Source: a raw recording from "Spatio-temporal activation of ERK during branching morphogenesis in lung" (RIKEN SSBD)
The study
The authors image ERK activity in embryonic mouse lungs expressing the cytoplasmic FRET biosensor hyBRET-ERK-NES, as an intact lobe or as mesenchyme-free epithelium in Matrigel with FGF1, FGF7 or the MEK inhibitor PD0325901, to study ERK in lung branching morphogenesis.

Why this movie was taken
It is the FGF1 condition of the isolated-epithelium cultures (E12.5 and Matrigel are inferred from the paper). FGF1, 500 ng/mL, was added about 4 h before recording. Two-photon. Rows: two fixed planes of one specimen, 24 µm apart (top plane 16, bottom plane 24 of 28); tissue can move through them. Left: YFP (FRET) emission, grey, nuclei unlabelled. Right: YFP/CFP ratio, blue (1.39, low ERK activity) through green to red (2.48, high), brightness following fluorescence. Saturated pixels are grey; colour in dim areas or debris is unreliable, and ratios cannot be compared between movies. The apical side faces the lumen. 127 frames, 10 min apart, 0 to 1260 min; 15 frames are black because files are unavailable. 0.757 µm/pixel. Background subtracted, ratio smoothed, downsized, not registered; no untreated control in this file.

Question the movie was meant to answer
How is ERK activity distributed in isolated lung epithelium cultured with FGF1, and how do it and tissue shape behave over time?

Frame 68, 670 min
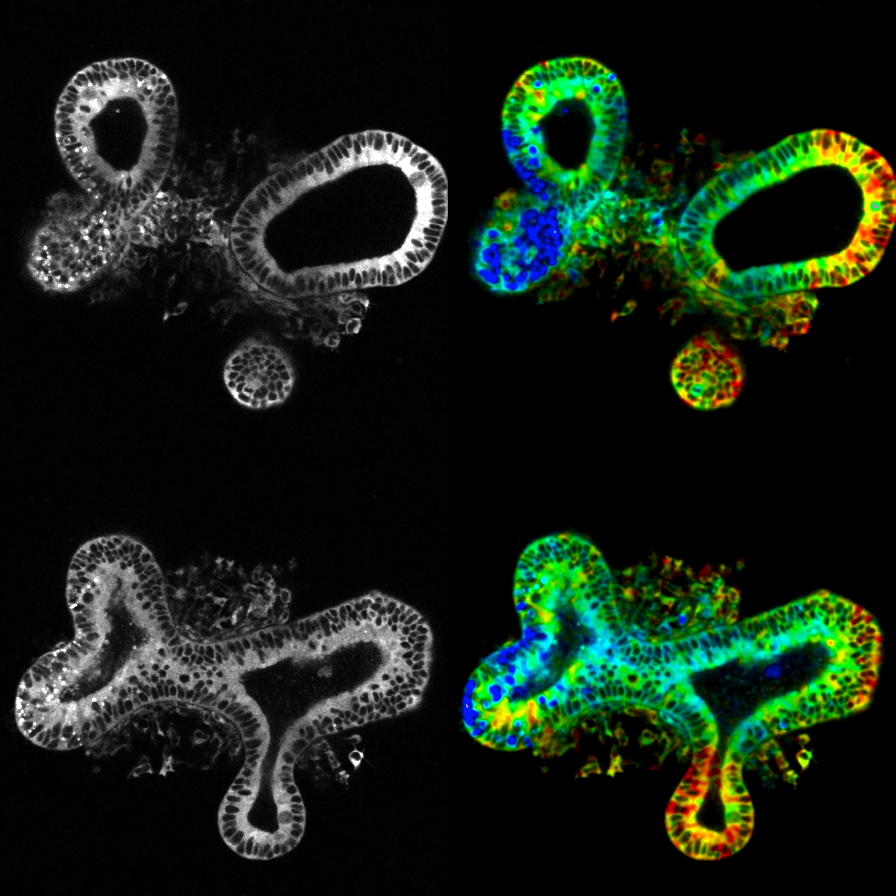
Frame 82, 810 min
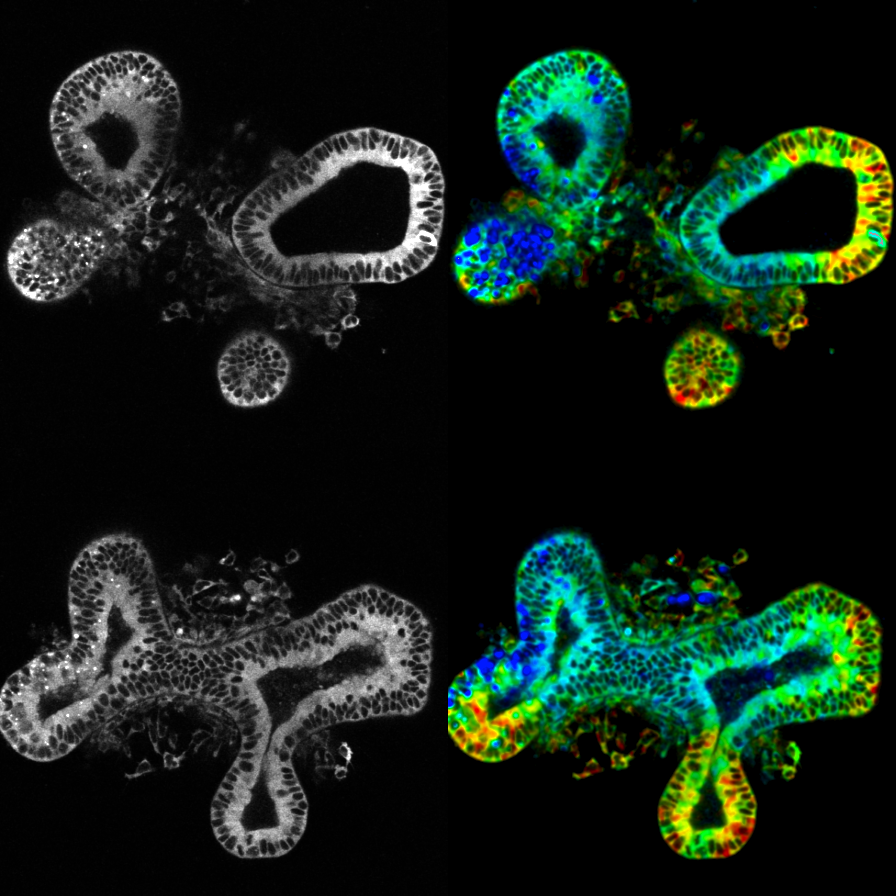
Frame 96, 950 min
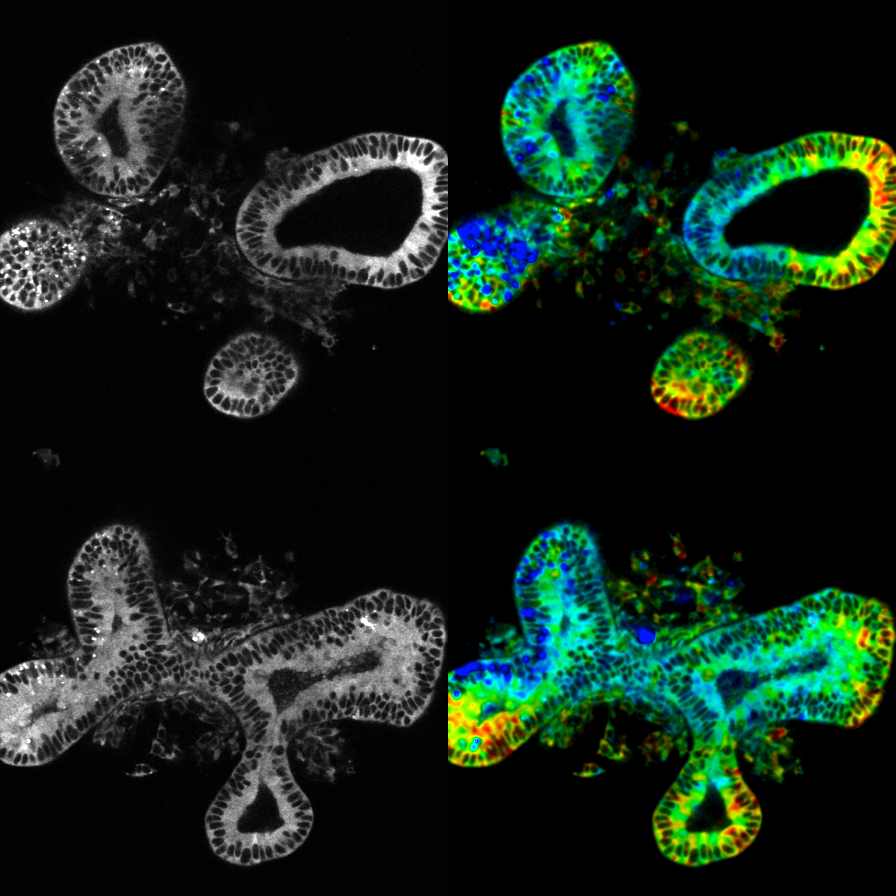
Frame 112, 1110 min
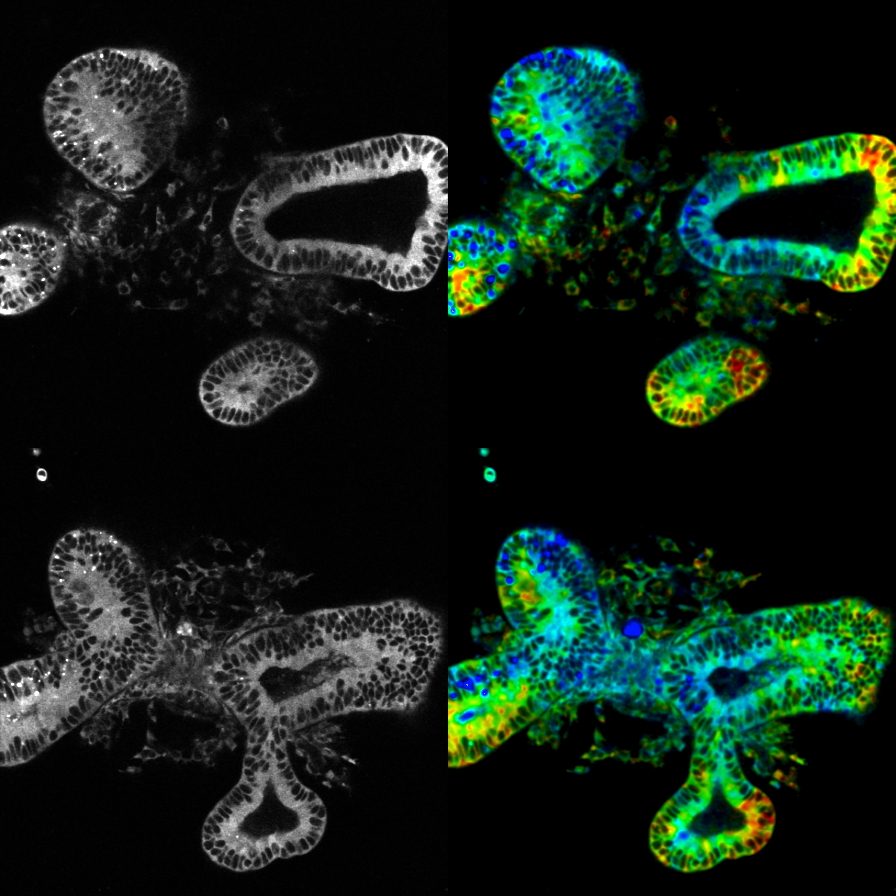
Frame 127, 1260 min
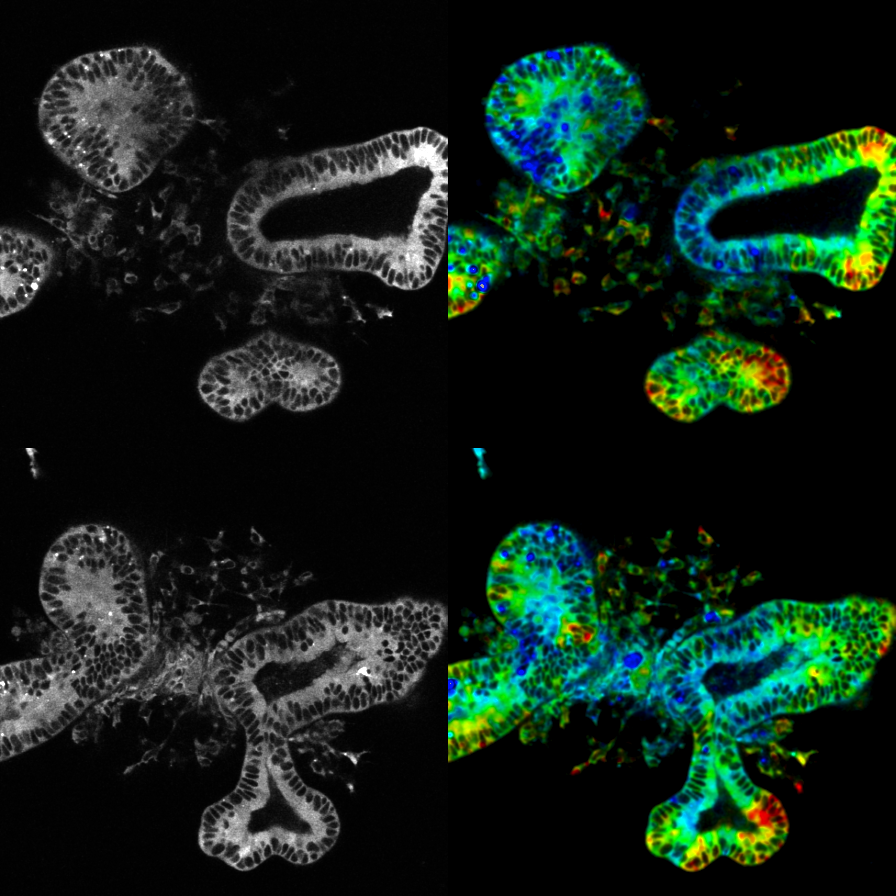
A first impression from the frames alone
A bud tip bifurcates with no mesenchymal cells visible at the cleft, with ERK lowest between the daughters in the upper plane. Seen: the wall flattens and dents from about 1000 min and the dent becomes a cleft in both planes by 1260 min. Loose cells lie on the neck side, none in the cleft. The upper middle is lower in ERK than both ends, although in the deeper plane some cells beside the notch stay high. Established: smooth muscle has been linked to tip bifurcation in intact mouse lung, whereas isolated epithelium can bud in FGF1. Inference: the epithelium can place its own cleft, perhaps by unequal growth or apical constriction. ERK pattern and dent arise within about 20-30 min of each other, so order is unresolved.

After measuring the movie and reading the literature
Isolated lung bud splits without cells in cleft
In a mouse lung epithelium stripped of its surrounding tissue and fed FGF1, one of four buds flattens, dents and starts to split in two although no outside cells are visible in the notch in the two planes filmed, as earlier work on isolated lung epithelium would lead one to expect.

One of four buds in one FGF1-treated explant flattens at its outer wall, dents and becomes two-lobed; no other clear split was seen, though two buds leave the field. The shape change is real. The dent reaches 9.8 µm in the bottom plane and 10.8 µm in the top one, from about 1-2 µm, while the bud widens by 30-38%. These are single optical planes, so projection did not make it, and drift in z alone would not deepen the same notch in both. The wall stops being convex at about 950 min in the bottom plane and 1050 min in the top one, earlier than reported; movement in z could contribute to that delay.

No cell is visible in the notch in 2 of 28 planes: both pockets are at background, while loose cells by the neck are obvious at the same gain. The remaining planes and a stain could not be checked, so absence of mesenchyme is inferred.

The ERK claim holds in 1 of 2 planes. In the top plane the cleft ends at 1.89 against about 2.11 on both sides, a difference absent at the start. Yet the neck-facing side is equally low, and ratio tracks brightness (r=0.54) about as well as curvature (r=0.57). In the bottom plane, which dents first, the cleft (1.99) lies between the lobes (1.92 and 2.17). Low ERK is thus not a consistent marker of this cleft. Order is unresolved.

The cause is untested. Buckling is possible: the lumen section shrinks after 1200 min as the notch deepens, and in the FGF7 movie a 10 µm notch disappears as the lumen swells. Against it, the FGF1 dent begins while its lumen section is still growing, and later shrinkage may simply be the notch pushing inward. That FGF7 notch also carries loose cells. Chick experiments do support buckling: dilation suppresses and collapse promotes budding. Constriction of the apical side at the cleft itself is unlikely, because that surface bulges into the lumen.

The main idea is not new. The nearest paper opened, a review, states that isolated lung epithelium branches in gel and that blocking smooth-muscle differentiation does not abolish branching. Lower pERK at a cleft than at the tips is reported in whole lung, and ERK rising with curvature in isolated epithelium. The source preprint could not be read. What is left is one live example in which a cleft forms without an ERK minimum in one of its two planes. It needs all 28 planes, more splits, and controlled pressure and ERK.

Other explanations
Not mutually exclusive; each probability stands alone.
1. Low ERK places the cleft (about 10%). For: top-plane cleft ends lower than both walls, and its ERK fall is not later than the flattening. Against: no minimum in the bottom plane, which dents first; the neck side is equally low without a comparable notch.
2. ERK follows curvature, as an account of the top-plane ERK pattern (about 50%). For: ratio-curvature r=0.57 over 24 outline bins; r=0.76 over time; relation published. Against: ratio correlates with brightness as well (r=0.54); r=-0.11 in the bottom plane; convex neck-side parts are low. In FGF7 the only usable notch readings (0-20 min) are -0.10, 0.00, -0.02, not a consistent minimum.
3. Unseen or unlabelled cells pinch the bud (about 15%). For: 2 of 28 planes; loose cells near the neck; the FGF7 notch does carry cells, so 1 of the 2 notches seen has them. Against: both FGF1 pockets are at background.
4. Tissue moving through fixed planes (under 5% for the whole event). Against: two lobes and a deepening notch in both planes. It could produce the delay between planes and the lumen-area change.
5. Apical constriction at the cleft itself (about 10%). Against: the apical wall there bulges into the lumen. Constriction in the daughters is untested.
6. Local Matrigel stiffness or attachment (about 10%): untestable here.

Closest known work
Nearest opened: PMC8212048 (review). Isolated lung epithelium in gel with growth factors forms branches (citing Nogawa and Ito 1995, Varner 2015, Conrad 2021); smooth muscle at the tip was proposed to drive clefting (Kim 2015), but blocking its differentiation genetically does not abolish branching (Young 2020). Same: branching without mesenchyme. Left as new: a live ERK record of one cleft.
PMC6156511 (opened): in E12.5 whole-lung bifurcation, cleft cells move slower and have less pERK than the two tips; pERK also high at tips of isolated endoderm. Same ERK contrast as our top plane. Differs: whole lung for the bifurcation, fixed stain.
PMC11364422 (opened): mesenchyme-free epithelium in FGF10, ERK FRET correlates with curvature (R² 0.41-0.45), tip splitting modelled. Differs: no movie of one split in the passages read.
PMC8126414 (opened): mesenchyme-free lung and kidney epithelium elongates and branches; pERK at tips. Differs: about elongation, fixed pERK.
PMC9536751 (opened): chick lung; dilation suppresses and collapse increases FGF10-induced buds. Differs: species, bead source, mesenchyme present.
PMC7396690 (opened): organoids branch in FGF; no ERK at clefts in the passages read.
PMC10300433, PMC10112963 (not opened, abstracts): mammary bifurcation with local cell-cycle or motility drop at the cleft.
PMC4522767, PMC4589145 (Varner 2015, Kim 2015): opening tried, unavailable.

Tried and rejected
ERK leading or trailing the dent: hinge intervals overlap, lag correlation flat. ERK minimum in both planes: fails in the bottom plane. Lumen shrinkage as the trigger: the dent begins while the lumen section grows. FGF7 notch ERK: tracking lost the notch after about 30 min and the script failed; the early readings (-0.10, 0.00, -0.02) show no consistent minimum and settle nothing. FGF7 dent depths from a check and lumen areas from checks are not used as exact values, because masks included debris or areas outside the lumen; the lumen swelling is taken from the images. Division and apical area were not measured. Processing: ratios were decoded from a smoothed, clipped 8-bit colour display, so absolute values are approximate and small differences could be smoothing or brightness effects. Single optical planes, not a projection, so overlapping depths cannot create the notch. Black frames were omitted; they leave gaps at 1070-1080, 1130-1150 and 1170 min.

